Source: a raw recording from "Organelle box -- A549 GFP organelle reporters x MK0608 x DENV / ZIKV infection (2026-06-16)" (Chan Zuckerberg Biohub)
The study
Live A549 human lung adenocarcinoma cells carry one GFP organelle marker and one mCherry virus reporter. Wells combine MK-0608, a chemical inhibitor of viral genome replication, or DMSO (vehicle) with infection or no infection. In this well (D2), cells received dengue virus (dose not given) and 30 uM MK-0608.

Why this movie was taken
It is one of 16 fields of this well, in a collection comparing drug and infection arms; comparison wells with this marker are uninfected with DMSO, uninfected with drug, and dengue with DMSO. It was not chosen for what it shows. Top left: GFP-TOMM20 (mitochondrial outer membrane), maximum projection that may miss part of the cell depth. Top right: label-free phase, one plane. Bottom left: mCherry pAL40, a dengue infection sensor; from general knowledge, such sensors are anchored in the endoplasmic reticulum and move to the nucleus when cut by the viral protease. Bottom right: merge, GFP green, mCherry magenta. Spinning-disk confocal, 0.353 µm per pixel, gamma 0.7, fixed contrast, no bleaching, drift or focus correction. Four frames at 0, 6, 12 and 18 h after the first, which was a few hours after virus addition; cells can move, divide or detach unseen between frames.

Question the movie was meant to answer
With MK-0608 present, does the sensor's location, mitochondrial arrangement or cell number change over 18 h after dengue virus addition, and in which cells?

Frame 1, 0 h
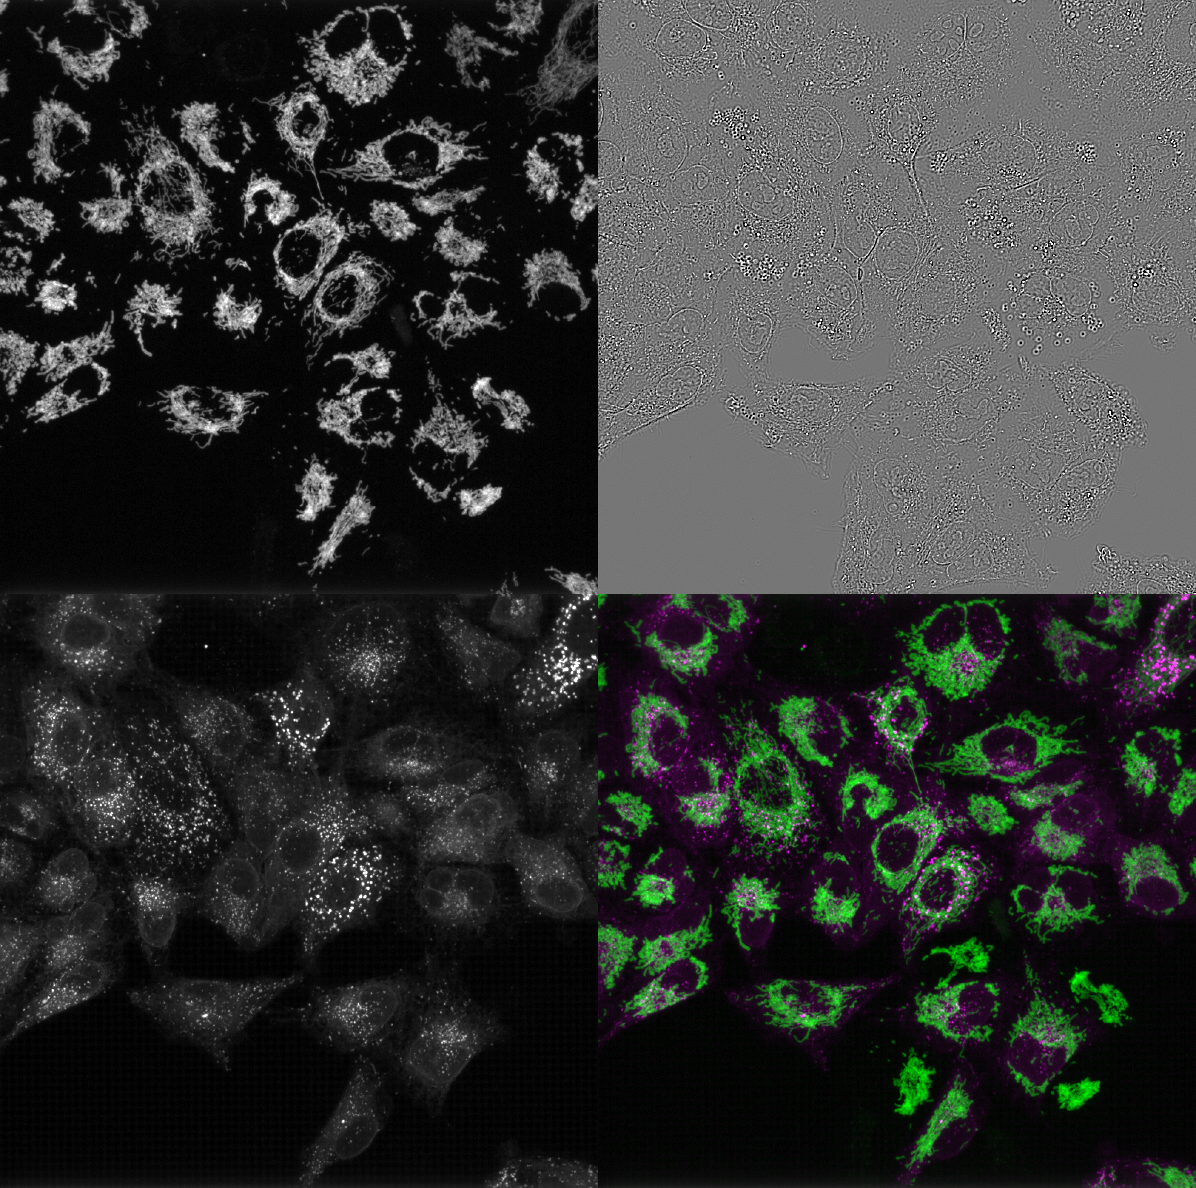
These A549 cells carry a test for dengue protein production. Dengue's positive-strand RNA is translated at the endoplasmic reticulum (ER) into a polyprotein that the viral NS2B-NS3 protease helps cut. In sensors of this type, that protease also frees mCherry from its ER anchor, letting it enter the nucleus. MK-0608, known from other work as a chain-terminating nucleoside that blocks the viral polymerase, should reduce the genomes available for translation; half-inhibition of flaviviruses is reported at 5 to 15 uM (PMC4862633), so 30 uM may slow replication rather than abolish it. TOMM20 follows mitochondria, which dengue is reported to elongate in some work and, in A549, to impair in fusion (PMC4696832).

At this start, the sensor looks uncut: it fills the cytoplasm, and many nuclei are darker than the cytoplasm beside them and outlined by a faint rim, as expected for ER continuous with the nuclear envelope. Nuclei under thin cytoplasm look relatively brighter even now, and a few are already lobed. Many cells also hold sensor puncta, large and bright in a few; these are possibly lysosomes or aggregates and are not evidence of cleavage. Expression varies: several cells at the lower edge have mitochondria but almost no sensor, so they cannot report infection, and the large puncta-rich cell at upper left has little diffuse sensor. Mitochondria range from long threads to crowded short rods beside the nucleus. The cells are spread and attached in a patchy sheet, some packed with refractile granules or droplets. Nothing here yet shows which cells took up virus.

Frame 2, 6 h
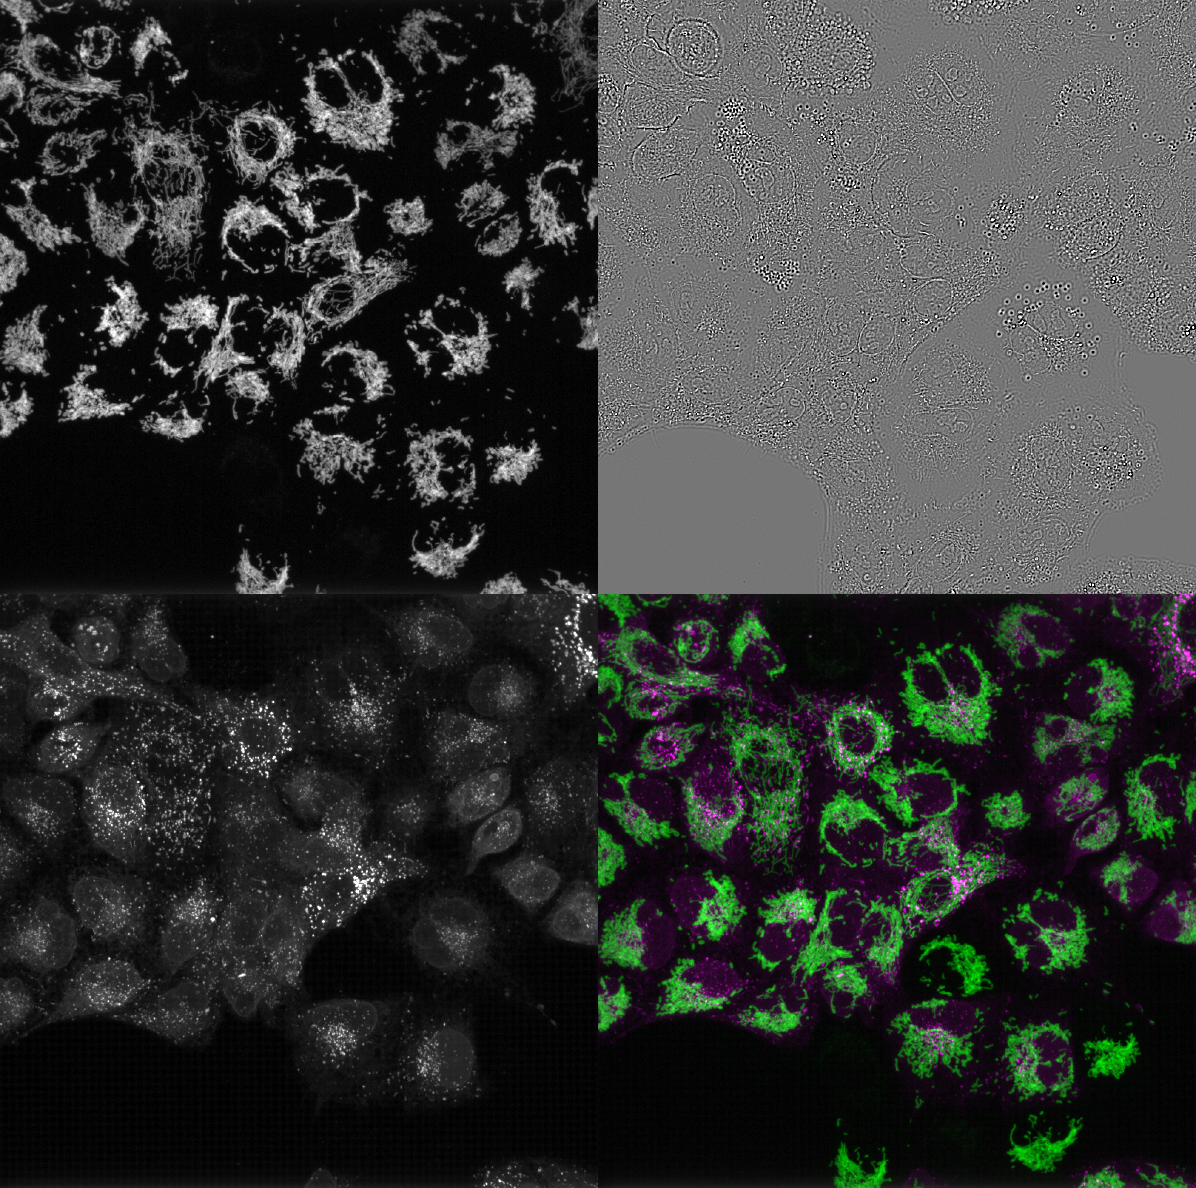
The cells stay attached and motile, and most sensor still looks uncut. In several cells, diffuse mCherry over the nucleus roughly matches the nearby cytoplasm, but nuclei in the uninfected wells, with or without drug, do the same at this time wherever cells are flat or crowded, so this is not evidence of cleavage. Most nuclei keep the rim expected of an ER-anchored sensor. One cell at the lower edge is a possible first responder: its nucleus is smooth, almost rimless and about two to four times brighter than most of the diffuse cytoplasm around it, though only slightly brighter than the nucleus of the probable same cell at 0 h. No cell shows a strongly bright nucleus with an emptied cytoplasm, whereas a dengue field without drug already has many plainly filled nuclei, as expected if MK-0608 is slowing protein production. The puncta persist.

The cells have moved closer along the lower left of the sheet, which now has a smooth, curved edge. Near the right side, two small adjoining cells are probably daughters of an unseen division. One cell at the upper left has rounded, with mitochondria forming a ring, perhaps entering mitosis or under stress. No clear net cell loss is visible.

Mitochondria remain networked: long threads in some cells, shorter rods in others, without the general elongation reported for dengue. Sensor-poor cells remain uninformative.

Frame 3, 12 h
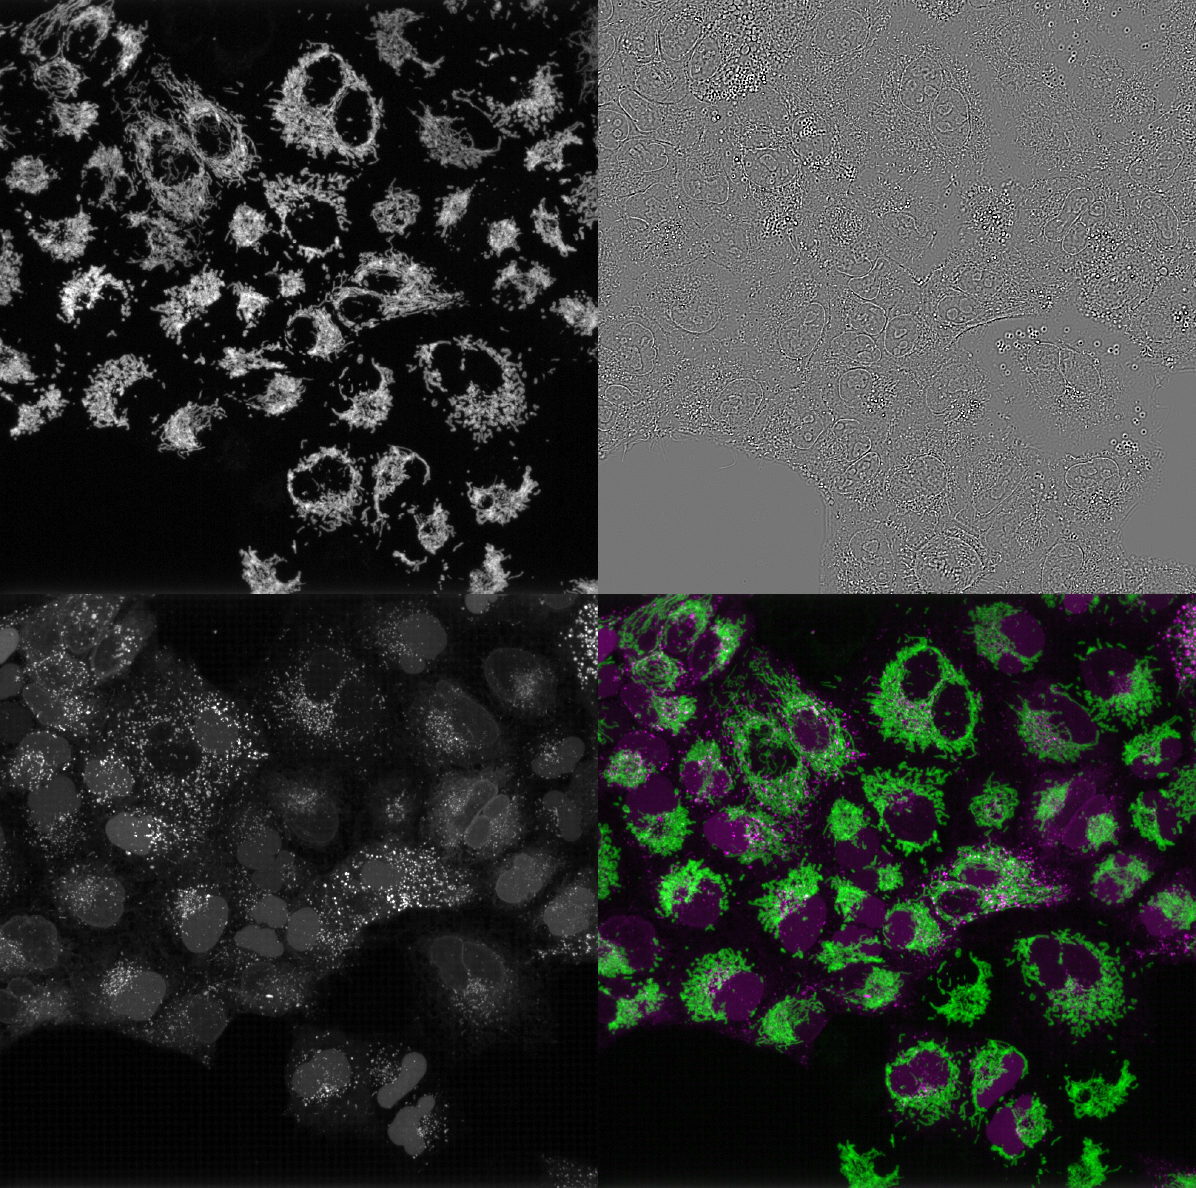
Many cells have now released mCherry from its ER anchor. Diffuse sensor fills smooth nuclei that outshine an emptied cytoplasm, clearest in the left half of the sheet, the crowded central cluster and two small adjoining cells at the lower edge. Uninfected cells given the same drug keep rimmed, unfilled nuclei at this time, as do uninfected cells in vehicle, so the release depends on infection and is best read as viral protease activity. In a related sensor without drug, nuclear signal began about 8 h after infection and was absent from mock cells (PMC9640912). Viral replication has probably continued at a reduced rate despite the drug: the dengue field without drug is further advanced now, with brighter nuclei in most cells. Protease made only from incoming genomes cannot be excluded, because nothing here reports viral RNA.

The response is uneven. The large puncta-rich cell at upper left keeps a dark nucleus, and the nuclei of the apparently binucleate cell are no brighter than their cytoplasm; both hold little diffuse sensor, so they are weak reporters. Several others still show rims, including a group at the upper left corner that keeps sensor in the cytoplasm. Puncta persist even beside bright nuclei.

The two small lower cells are probably daughters of an unseen division. The sheet stays attached, without obvious net loss. Mitochondria are compact beside many nuclei and remain a mix of threads and short rods, with no general elongation accompanying cleavage.

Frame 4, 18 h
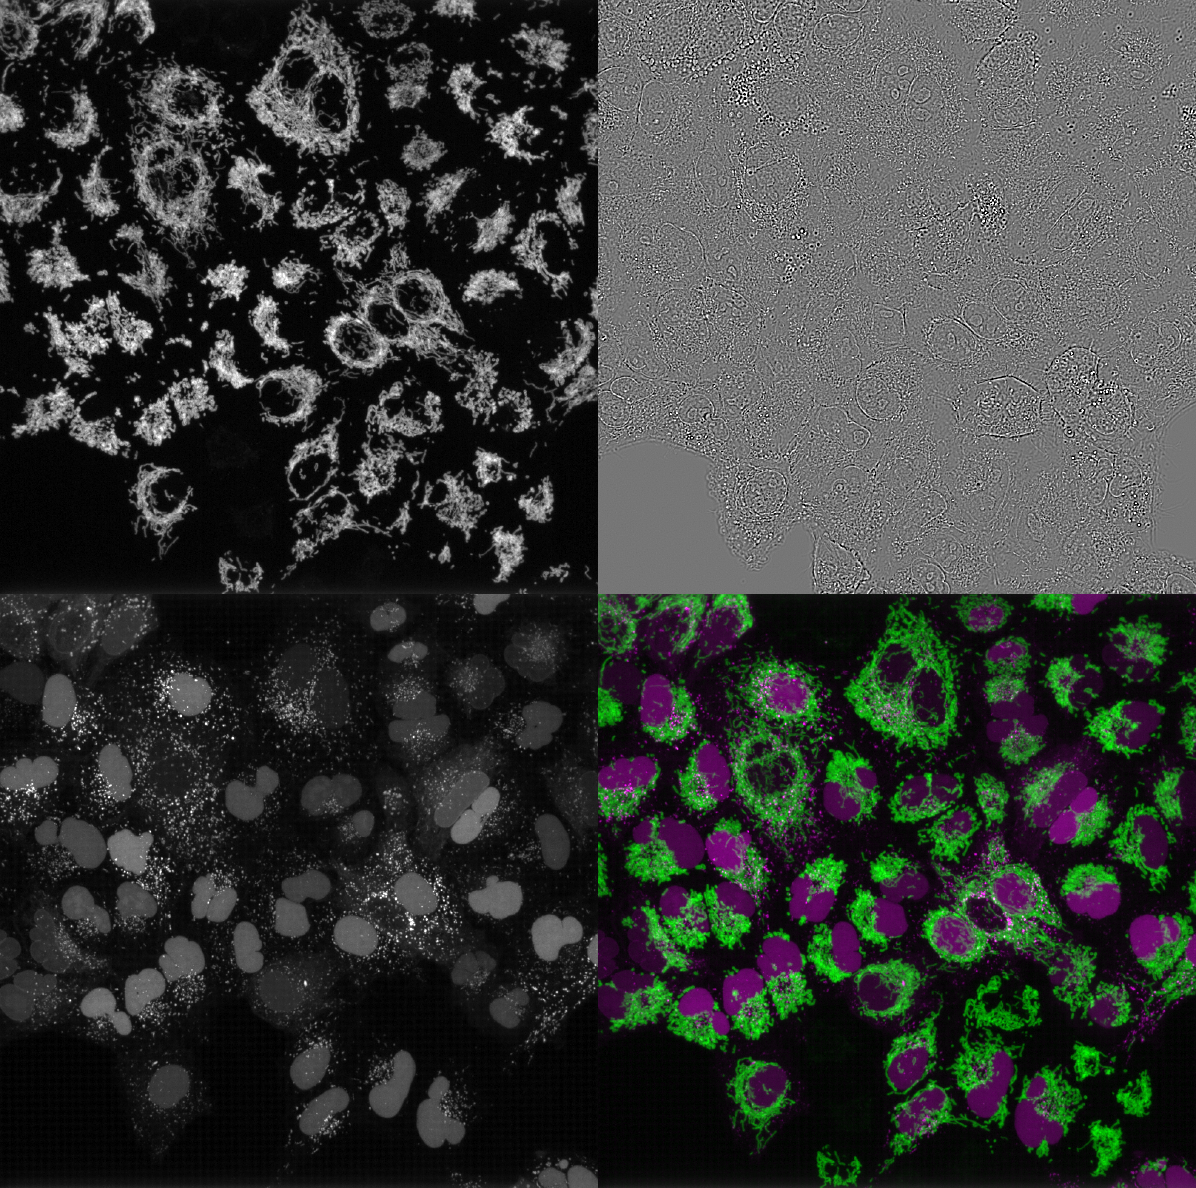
Sensor cleavage has spread to most cells that express enough sensor to judge: more nuclei now hold smooth mCherry over a depleted cytoplasm, and many outshine those at 12 h; the nucleus beside the puncta-rich cell is about three times brighter. Uninfected cells, with or without drug, still show no such nuclei, so the continued rise points to active viral protease and fits replication slowed but not stopped by MK-0608. The dengue field without drug had reached a comparable state by about 12 h.

Many bright nuclei are notched or kidney-shaped, with compact mitochondria and sensor puncta beside the notch. In other work, the ER-derived compartment of Zika-infected cells bends the nucleus into a bean shape, and dengue builds a similar compartment (PMC8699624). That could apply here, but lobed nuclei beside puncta also occur in uninfected wells and in this field at 0 h, and a filled nucleus shows its outline more plainly. Crowded short rods are likewise common in uninfected cells, while some bright-nucleus cells keep threads, so no mitochondrial change can be tied to cleavage.

The binucleate cell has begun a weak response: both nuclei are smooth and nearly twice as bright as at 12 h, though far dimmer than most. The puncta-rich cell's nucleus only matches its sparse diffuse sensor, the middle of three central cells stays dark, and some upper-left cells still hold sensor in the cytoplasm. Cells have moved into the gap on the right side of the sheet, and none of this brings visible net loss. Sensor-poor cells at the lower right remain uninformative.

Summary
Dengue RNA is translated at the ER into a polyprotein that the viral protease helps cut; in sensors of this type, that protease also releases mCherry to enter the nucleus. MK-0608 should limit the polymerase and so the protease supply. At 0 h the sensor looked uncut, filling the cytoplasm around rimmed, often darker nuclei. At 6 h little had changed: nuclei matching their cytoplasm were no different from those in uninfected wells, with one possible first responder. By 12 h many cells had smooth nuclei brighter than a depleted cytoplasm, and by 18 h most judgeable cells did, many more strongly. Uninfected fields, with or without drug, showed no such nuclei, so the release depends on infection. This staggered, later rise fits protease building up while replication is slowed but not stopped, though viral RNA is not reported. Mitochondria stayed a mix of threads and short rods, as in uninfected cells. The cells kept moving into open space, some probably divided unseen, and the sheet stayed attached.

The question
The movie answers partly. Sensor location clearly changes: no convincing shift at 6 h beyond one possible cell, nuclear in many cells at 12 h and in most sensor-expressing cells at 18 h. The binucleate cell responds only weakly by 18 h; the puncta-rich cell, one central cell and some upper-left cells do not clearly respond; sensor-poor cells cannot report. No mitochondrial change can be assigned to infection: compact, short rods occur at 0 h and in uninfected wells, and no general elongation appears. No net loss is visible; more cells occupy the field at 18 h, though division and migration cannot be separated. Compared with one dengue field without drug, already filling nuclei at 6 h, strong sensor release here comes roughly 6 h later, and a second field of this well is similarly late. That suggests MK-0608 delays dengue but does not prevent it; more fields and wells are needed to size the delay.

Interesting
1. At 18 h many bright nuclei are notched or lobed, with mitochondria and puncta packed beside the notch. ER-derived replication compartments could be pressing on them, as seen with Zika and probably dengue (PMC8699624). Confident in the shape, less in the cause, since some uninfected nuclei are lobed too and filling makes outlines clearer. Nuclear dye in all wells, with double-stranded RNA, NS3 and lamin staining, would test it.

2. The large binucleate and puncta-rich cells lag behind their neighbours: the first gains only dim nuclei by 18 h and the second no clear signal. Both have little diffuse sensor from the start, so they may be poor reporters rather than uninfected; late infection or dilution of protease in a large cell is also possible. Low confidence, from two cells. NS3 or viral RNA staining would separate these.

3. Sensor puncta persist beside bright nuclei after diffuse cytoplasmic sensor has emptied, and uninfected cells hold them too. They may be a pool beyond the protease's reach, such as mCherry in lysosomes. Persistence is fairly certain, identity a guess. Lysosomal dye, an ER marker and a cleavage-resistant sensor would test it.

